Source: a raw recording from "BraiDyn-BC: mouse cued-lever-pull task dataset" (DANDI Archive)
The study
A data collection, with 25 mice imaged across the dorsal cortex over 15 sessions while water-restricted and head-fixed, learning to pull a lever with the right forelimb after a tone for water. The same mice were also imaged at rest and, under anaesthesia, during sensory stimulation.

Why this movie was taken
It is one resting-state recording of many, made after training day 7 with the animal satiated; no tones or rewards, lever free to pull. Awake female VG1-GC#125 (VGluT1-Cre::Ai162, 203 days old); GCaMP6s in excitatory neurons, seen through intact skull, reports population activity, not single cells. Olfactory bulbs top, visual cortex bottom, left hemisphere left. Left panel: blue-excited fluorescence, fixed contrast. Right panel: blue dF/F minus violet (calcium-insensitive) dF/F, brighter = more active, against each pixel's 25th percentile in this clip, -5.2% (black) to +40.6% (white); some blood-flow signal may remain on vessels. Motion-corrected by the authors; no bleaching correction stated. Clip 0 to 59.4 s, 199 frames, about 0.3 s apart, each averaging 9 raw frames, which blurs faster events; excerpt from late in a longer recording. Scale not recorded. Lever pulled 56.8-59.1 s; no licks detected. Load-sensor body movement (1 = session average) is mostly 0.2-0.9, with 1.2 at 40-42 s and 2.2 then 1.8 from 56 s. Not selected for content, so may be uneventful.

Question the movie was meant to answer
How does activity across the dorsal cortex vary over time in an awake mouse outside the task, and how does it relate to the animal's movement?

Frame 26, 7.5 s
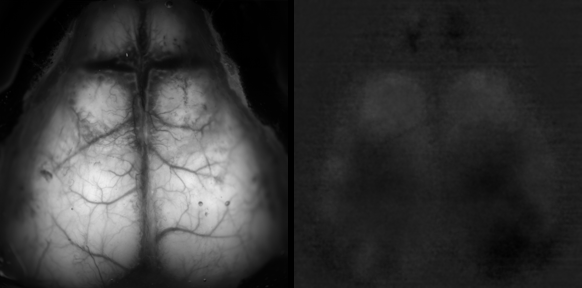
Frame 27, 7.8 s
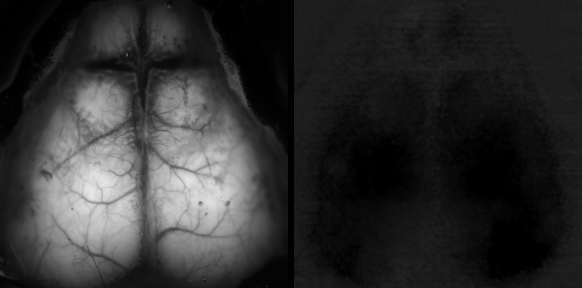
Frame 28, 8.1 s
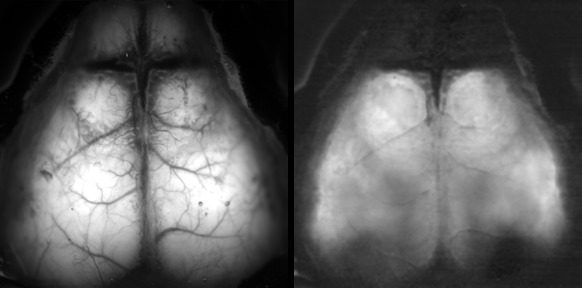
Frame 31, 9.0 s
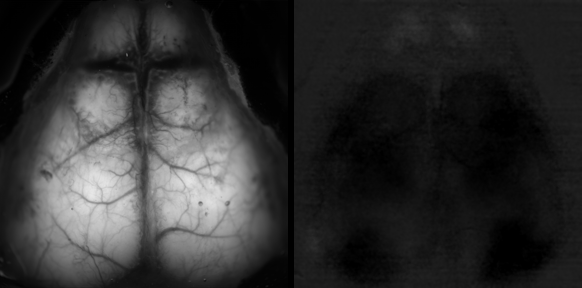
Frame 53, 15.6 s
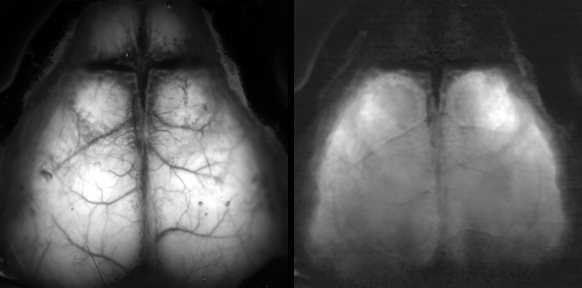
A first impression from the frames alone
About eighteen abrupt bilateral bursts with nearly stereotyped duration but varying size and map. Seen: surges, many within one or two 0.3 s steps, mostly collapse within 0.6-0.9 s whatever their size, with hot spots moving between left frontal, right frontal, right posterolateral and left posterior cortex. Known: GCaMP6s decays slowly, so such collapses imply very brief firing; interictal-like bilateral events are reported in some GCaMP6 lines [PMC5604087]. Inference: a common recruitment and shut-off process, either interictal-like hyperexcitability or up-down dynamics of drowsy rest. The moving hot spot and graded size do not fit a single abnormal focus. This matters for anyone using the dataset as normal resting activity.

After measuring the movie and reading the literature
Brief cortex-wide bursts in quiet mice at rest
In one minute a resting mouse showed 17 brief flashes of activity over much of the cortex on both sides, with changing patterns; a second of three resting mice did much the same, and the flashes may be the on-off activity of quiet wakefulness rather than epilepsy, but no electrical recording or usable video was available to tell.

The decisive tests could not be run: electrocorticography, pupil and face video, and 30 Hz traces. The one available test within the main clip, bursts against two-second movement means, found nothing. Cause is therefore inferred.

What is seen is clear. In one minute, with the mouse mostly still, its cortex lit up 17 times and went dark in about half a second. The count is 15-18 for thresholds from 5 to 13 points. Raw blue fluorescence shows the same events; pixels outside the cortex follow only at scattered-light strength, and the bulbs largely do not follow. Twelve of 17 bursts raise at least 91% of cortical pixels, on both sides, but the hot spots move. Frontal exceeds posterior cortex in 14 of 17.

All 17 are brief, narrower and more uniform than in spectrum-matched surrogates. 'Stereotyped duration' goes too far: widths sit near the sampling limit, and rebinning to 0.6 s raises their CV from 0.20 to 0.49.

Another resting mouse has 17 narrow peaks of 18, with more posterior maps; a third, restless, has 3 of 10. Task clips have 4 of 13 and 0 of 16 in the same mouse and 1 of 10 in another. Matched for large size, this mouse's rest bursts collapse faster than its task peaks (13 against 9 events), though continuing movement may prolong the latter. In the one closing lever bout, bursts give way to a plateau. Narrow peaks favour stillness in one resting mouse and in the three together (both p = 0.033), not in the main mouse or the third alone.

UP-like bursts of quiet wakefulness are the best account, about 55%. Interictal-like events, about 20%, match rate, size and frontal bias in PMC5604087, but VGluT1 (Slc17a7) lines were rarely affected there (1 of 5, 0 of 7), and the dataset's authors report no such events (Fig. S2 not seen). Small movements, about 20%, remain open: burst maps resemble pre-pull maps (0.94), but also broad task peaks (0.83). Fast collapse is consistent with very brief firing; active silencing was not supported (undershoot p = 0.13).

Nearest opened papers are PMC5604087 and PMC5401891, the latter on global waves during recovery from anaesthesia. What is left as new is modest: burst trains in 2 of 3 sampled resting mice of this line. One-minute excerpts cannot say how common they are in the sessions or the other 22 mice.

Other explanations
1. Interictal-like hyperexcitability from the transgenes, about 20%. For: large (>10%), brief, bilateral, 0.29 Hz, minimum interval 0.9 s, frontal over posterior in 14 of 17, a separated high-prominence narrow cluster, all features in PMC5604087; Ai162 carries tTA. Against: Slc17a7 lines were affected in 1 of 5 (Camk2a-tTA;Ai93) and 0 of 7 (Ai95) mice there, though Ai162 was not tested; maps vary, posterior leading in 3 of 17 here and 7 of 18 in VG1-51; none of 16 peaks is narrow in one task clip of the mouse; the authors state they saw no aberrant short, large events. State dependence alone does not exclude interictal events.
2. Unrecorded small movements (whisking, twitches, aborted pulls), about 20%. For: mean burst map correlates 0.94 with the mean map of sharp pre-pull peaks. Against or weak: that map also correlates 0.83 with broad task peaks and 0.80 with the task SD map, so the resemblance is only partly specific; narrow peaks favour still bins in VG1-51. Two-second load means cannot see twitches.
3. Illumination, blood flow, head motion or display artefact, <5%.
The first reader's inference of very brief firing is reasonable: collapse is faster than Thy1-GCaMP6s single-cell half-decays of 0.36-0.65 s (another line) and than same-mouse task peaks. Task peaks are followed by movement, so ongoing firing may prolong them. A common shut-off process is untested.

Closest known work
PMC5604087 (opened), nearest: bilateral, large, brief widefield flashes in GCaMP6 lines, 0.1-0.5 Hz. Differs: mainly Emx1-Cre;Ai93, LFP-supported, usually weak in visual cortex; Ai162 not in its table.
PMC5401891 (opened): voltage-imaged global events recruiting >=50% of imaged cortex in several motifs; cites slow waves in resting wakefulness. Differs: recovery from anaesthesia, 2.35 Hz.
PMC5648115 (opened): Thy1-GCaMP6 in awake and anaesthetised mice; ~1.5 Hz global peak only under anaesthesia.
PMC5328594 (abstract only): spontaneous mesoscale motifs, awake and anaesthetised.
Daigle 2018 and Reimer 2014 could not be opened.
Left as new: only that such burst trains occur in 2 of 3 resting VGluT1-Cre;Ai162 mice sampled, with variable maps.

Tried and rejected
Lamp flicker, duplicated frames, subtraction artefact. Post-burst undershoot: 17 of 17 dip on a min-based measure, but an unbiased window gave p = 0.13 and 0.12 (VG1-51), dropped. Bulb brightening just after bursts: p = 0.09 and 0.22, dropped. Movement dependence in the main clip: none. Fixed duration: surrogates support it at 0.3 s for VG1-125 only (VG1-51 CV 0.87 against 0.49, driven by one 3.5 s peak), and 0.6 s rebinning does not. Specific likeness to pre-pull maps: weakened by the controls in a check. The main clip's count is not an extreme of peak number: surrogates have more peaks (26.4); what stands out is their narrow, skewed, abrupt form.
Could processing or excerpting produce it? Averaging 9 raw frames and violet subtraction cannot create the bursts, which are in raw blue, but averaging does blur and help equalise widths. The dF/F baseline and colour scale affect size, not timing. A one-minute excerpt may over-represent a burst-rich period, so the rate is not a session rate.

